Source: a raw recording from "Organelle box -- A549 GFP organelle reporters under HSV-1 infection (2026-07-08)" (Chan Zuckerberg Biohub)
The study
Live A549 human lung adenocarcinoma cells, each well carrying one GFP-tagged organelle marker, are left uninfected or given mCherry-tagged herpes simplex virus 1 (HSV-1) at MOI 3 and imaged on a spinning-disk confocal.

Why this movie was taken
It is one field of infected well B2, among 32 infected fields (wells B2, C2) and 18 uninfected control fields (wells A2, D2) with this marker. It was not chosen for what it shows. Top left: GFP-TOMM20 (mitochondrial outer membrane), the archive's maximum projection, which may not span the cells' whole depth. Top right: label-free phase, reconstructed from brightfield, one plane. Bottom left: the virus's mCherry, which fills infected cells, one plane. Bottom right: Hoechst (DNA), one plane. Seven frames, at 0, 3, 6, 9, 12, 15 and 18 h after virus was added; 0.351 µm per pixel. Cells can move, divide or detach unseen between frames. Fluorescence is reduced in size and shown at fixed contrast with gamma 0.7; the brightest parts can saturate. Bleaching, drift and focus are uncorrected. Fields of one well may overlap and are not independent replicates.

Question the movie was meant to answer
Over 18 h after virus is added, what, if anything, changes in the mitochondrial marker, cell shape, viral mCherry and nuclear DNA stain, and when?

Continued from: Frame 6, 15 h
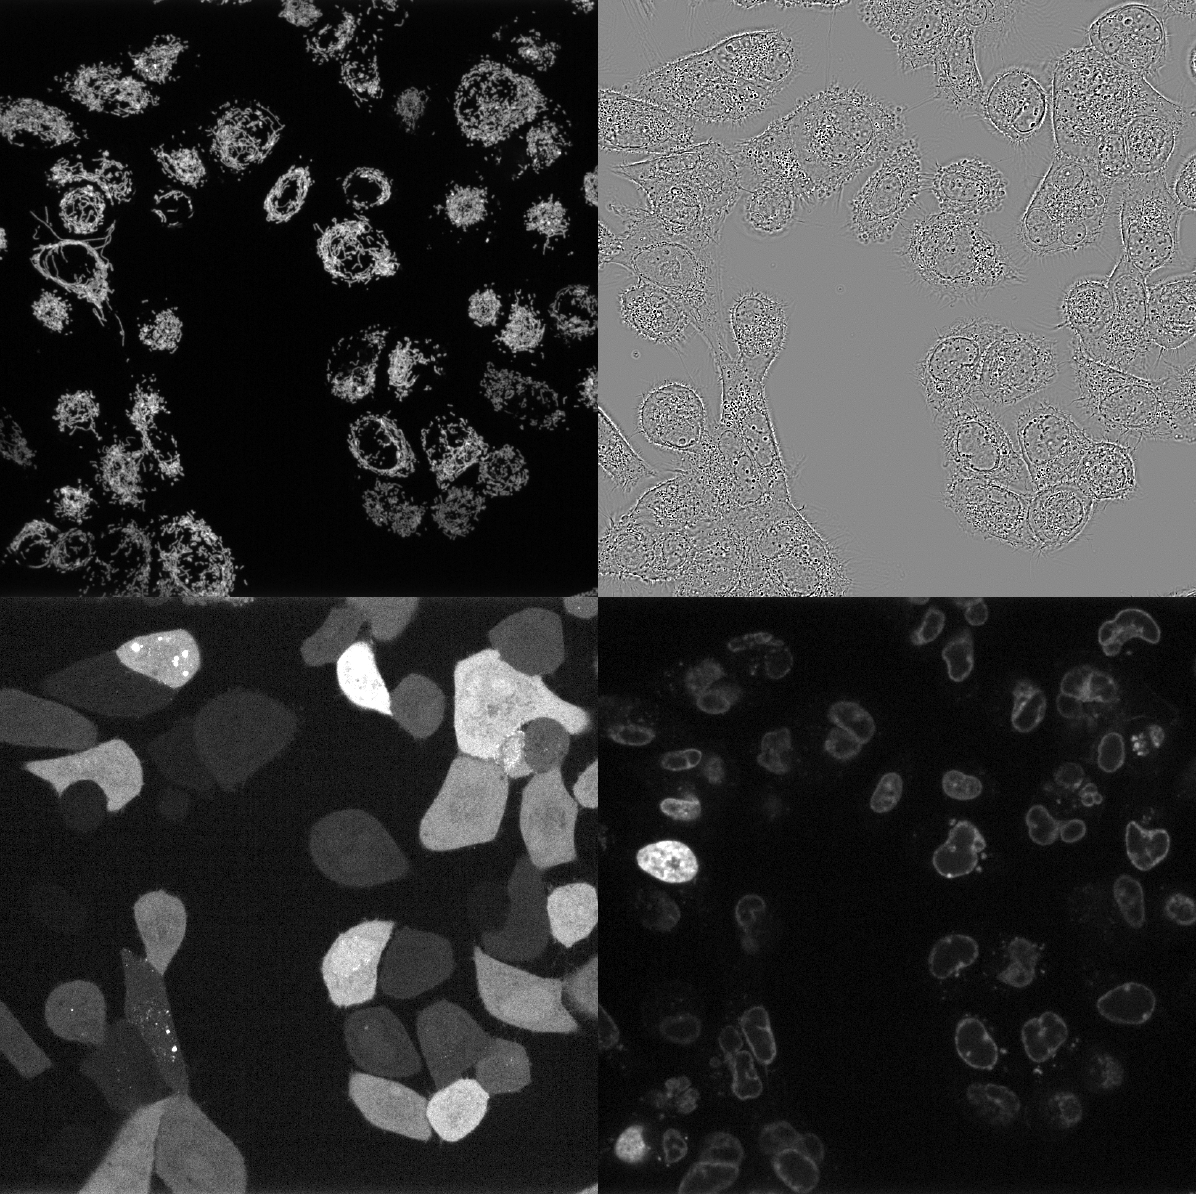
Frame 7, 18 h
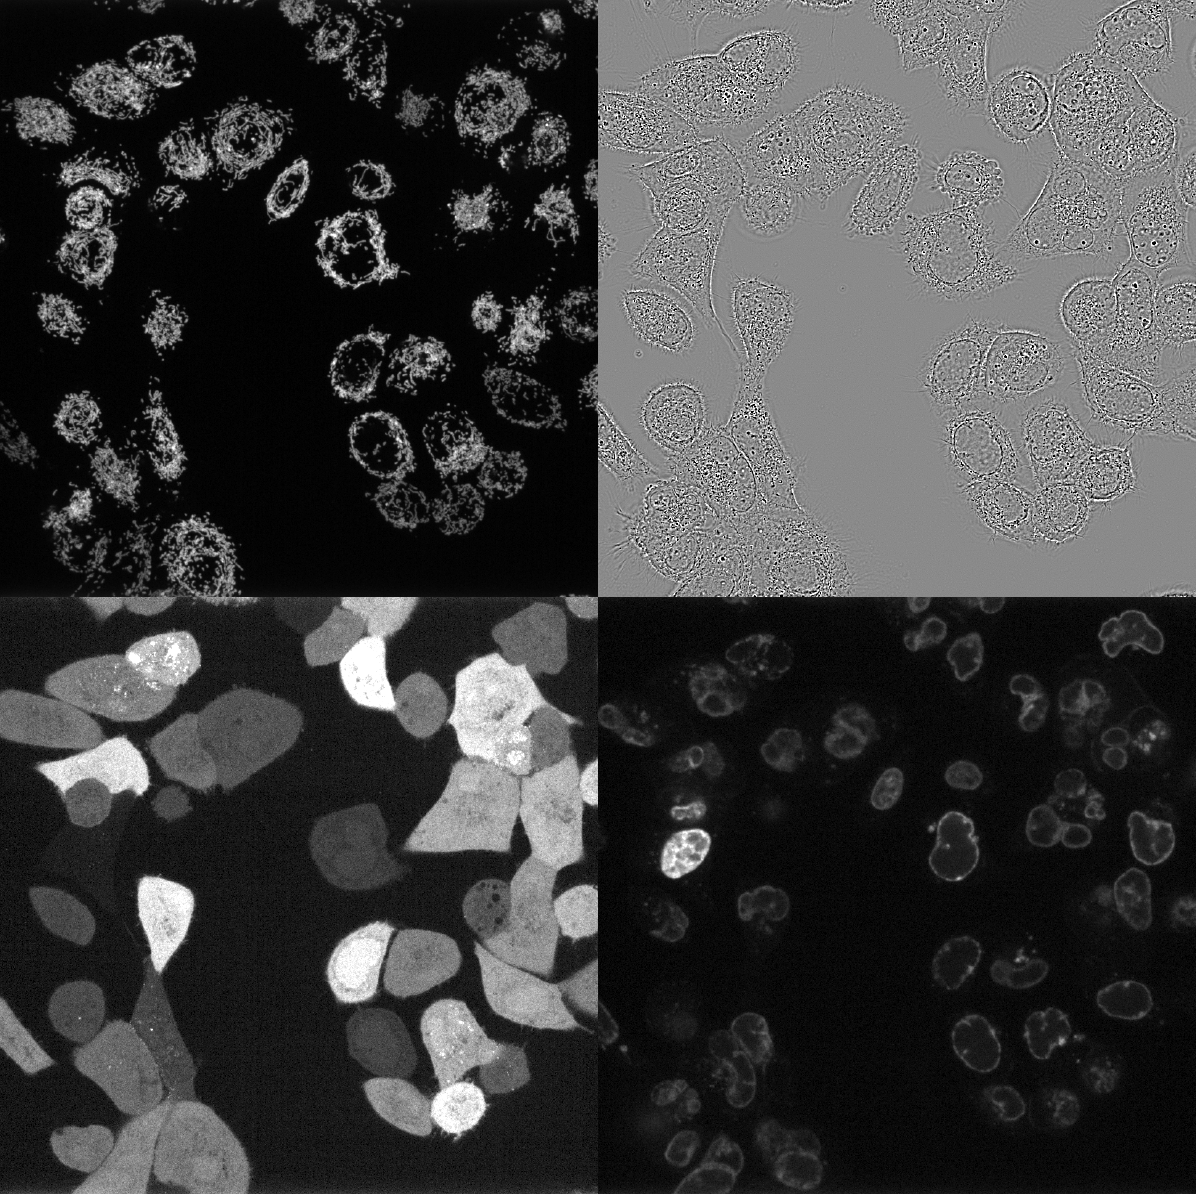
HSV-1 gene expression now extends to nearly every cell, but the infected layer has not visibly lysed. Late cells strengthen, including one that was barely detectable at 15 h and now has round vacuoles that exclude mCherry, while the club-shaped cell rises from moderate to near saturation. One bright-nucleus cell slips out of the focal plane, leaving only a haze, so loss of single cells cannot be ruled out.

The cell that kept long TOMM20 filaments at 15 h is now barely mCherry-positive; its mitochondria have drawn into a compact perinuclear network, and its bright nucleus has coarser dark gaps. Both changes fall in the same interval, so their order is unknown. The two small paired cells are still mCherry-negative. Their nuclei remain small and mostly unrimmed, yet their mitochondria also form compact rings, so that arrangement alone does not mark infection.

Elsewhere nuclei keep swelling and thinning centrally: two have reached about 300 and 370 µm² with smooth Hoechst rims inside rings of mitochondria, yet their cells remain fairly dim, so reporter level does not simply measure nuclear damage. In one bright cell, mCherry is stronger over the nucleus, perhaps from nuclear accumulation.

Short fragments and perinuclear rings dominate TOMM20. Uninfected fields at this age keep flat cells with plain nuclei, but also many short mitochondria, so the rise in fragmentation since 9 h is more telling than the final shape. In other cells HSV-1 inhibits fusion and gathers mitochondria near the nucleus (PMC13585023, a preprint).

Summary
HSV-1 turns these A549 cells over to viral gene expression cell by cell, while most stay attached. No mCherry was detectable at 0 or 3 h. One cell showed a faint haze at 6 h, several were positive at 9 h, most by 15 h and nearly all by 18 h; a pair of small cells stayed negative. Uneven viral dose and onset probably explain the stagger; onset varied by more than 3 h in another mCherry HSV-1 study (PMC5671993). Secondary infection could add late cells. The sheet began loosening at 6 h and was clearly retracting at 9 h, including cells without detectable mCherry, whereas three uninfected fields spread and gained nuclei. From 9 h, and more widely at 12–18 h, Hoechst thinned inside nuclei and remained at their rims, while some nuclei enlarged. Growing viral replication compartments probably displace the chromatin, as known from other work (PMC6832731). Mitochondria changed in two phases: networks became slightly longer by 3–9 h, then broke into shorter pieces and perinuclear rings at 12–18 h, suggesting altered fission, fusion or transport. No widespread lysis was visible.

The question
The movie, set beside uninfected fields, answers most of this. The mCherry timing is clear: undetectable at 0–3 h, faint in one cell at 6 h, in several at 9 h, and nearly universal at 18 h. Nuclear change is also convincing: chromatin rims appear in some cells at 9 h and are widespread by 15–18 h, and tracked nuclei grew from about 190–230 to 245–370 µm². Overall Hoechst dimming is not specific, because it also fell by 41–55% in three uninfected fields, against about 67% here. Cell cover fell from about 84% to 76% here but rose to nearly 100% in those fields, so retraction is associated with infection although not restricted to mCherry-positive cells. Free mitochondrial ends fell below uninfected values by 3–9 h, then rose by about 40% between 9 and 18 h, ending only slightly above them. Total TOMM20 signal fell by about a third, but bleaching is uncorrected. Cause remains unproven at the molecular level, and three-hour gaps prevent precise onset times.

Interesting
1. Two small cells, probably sisters born before 3 h, stayed mCherry-negative through 18 h with small, mostly unrimmed nuclei; three cells with very bright nuclei were also negative at 12 h. Cell-cycle state may delay or block viral expression: elsewhere 70% of infected cells that divided made no further viral reporter (PMC5676043). Low virus dose is an alternative, and a probable daughter of another division became strongly positive. Cell-cycle reporters and viral-genome labelling, tracked across many cells, would test this.

2. At 18 h, two fairly dim cells had large, rim-stained nuclei, so reporter level and nuclear remodelling seem uncoupled. I am fairly confident of the mismatch, less of its cause; single-plane sampling or reporter timing may contribute. ICP8 staining, viral-DNA FISH and three-dimensional nuclear volumes could separate these.

3. Granular cells carried surface blebs from 0 h, yet the cluster was smoother and mCherry-positive by 15 h. Blebbing, granular cells also occur in an uninfected well, so the state is probably pre-existing stress that does not prevent infection. The change is clear, its cause uncertain. Viability dyes and frequent imaging of matched mock cells would test this.

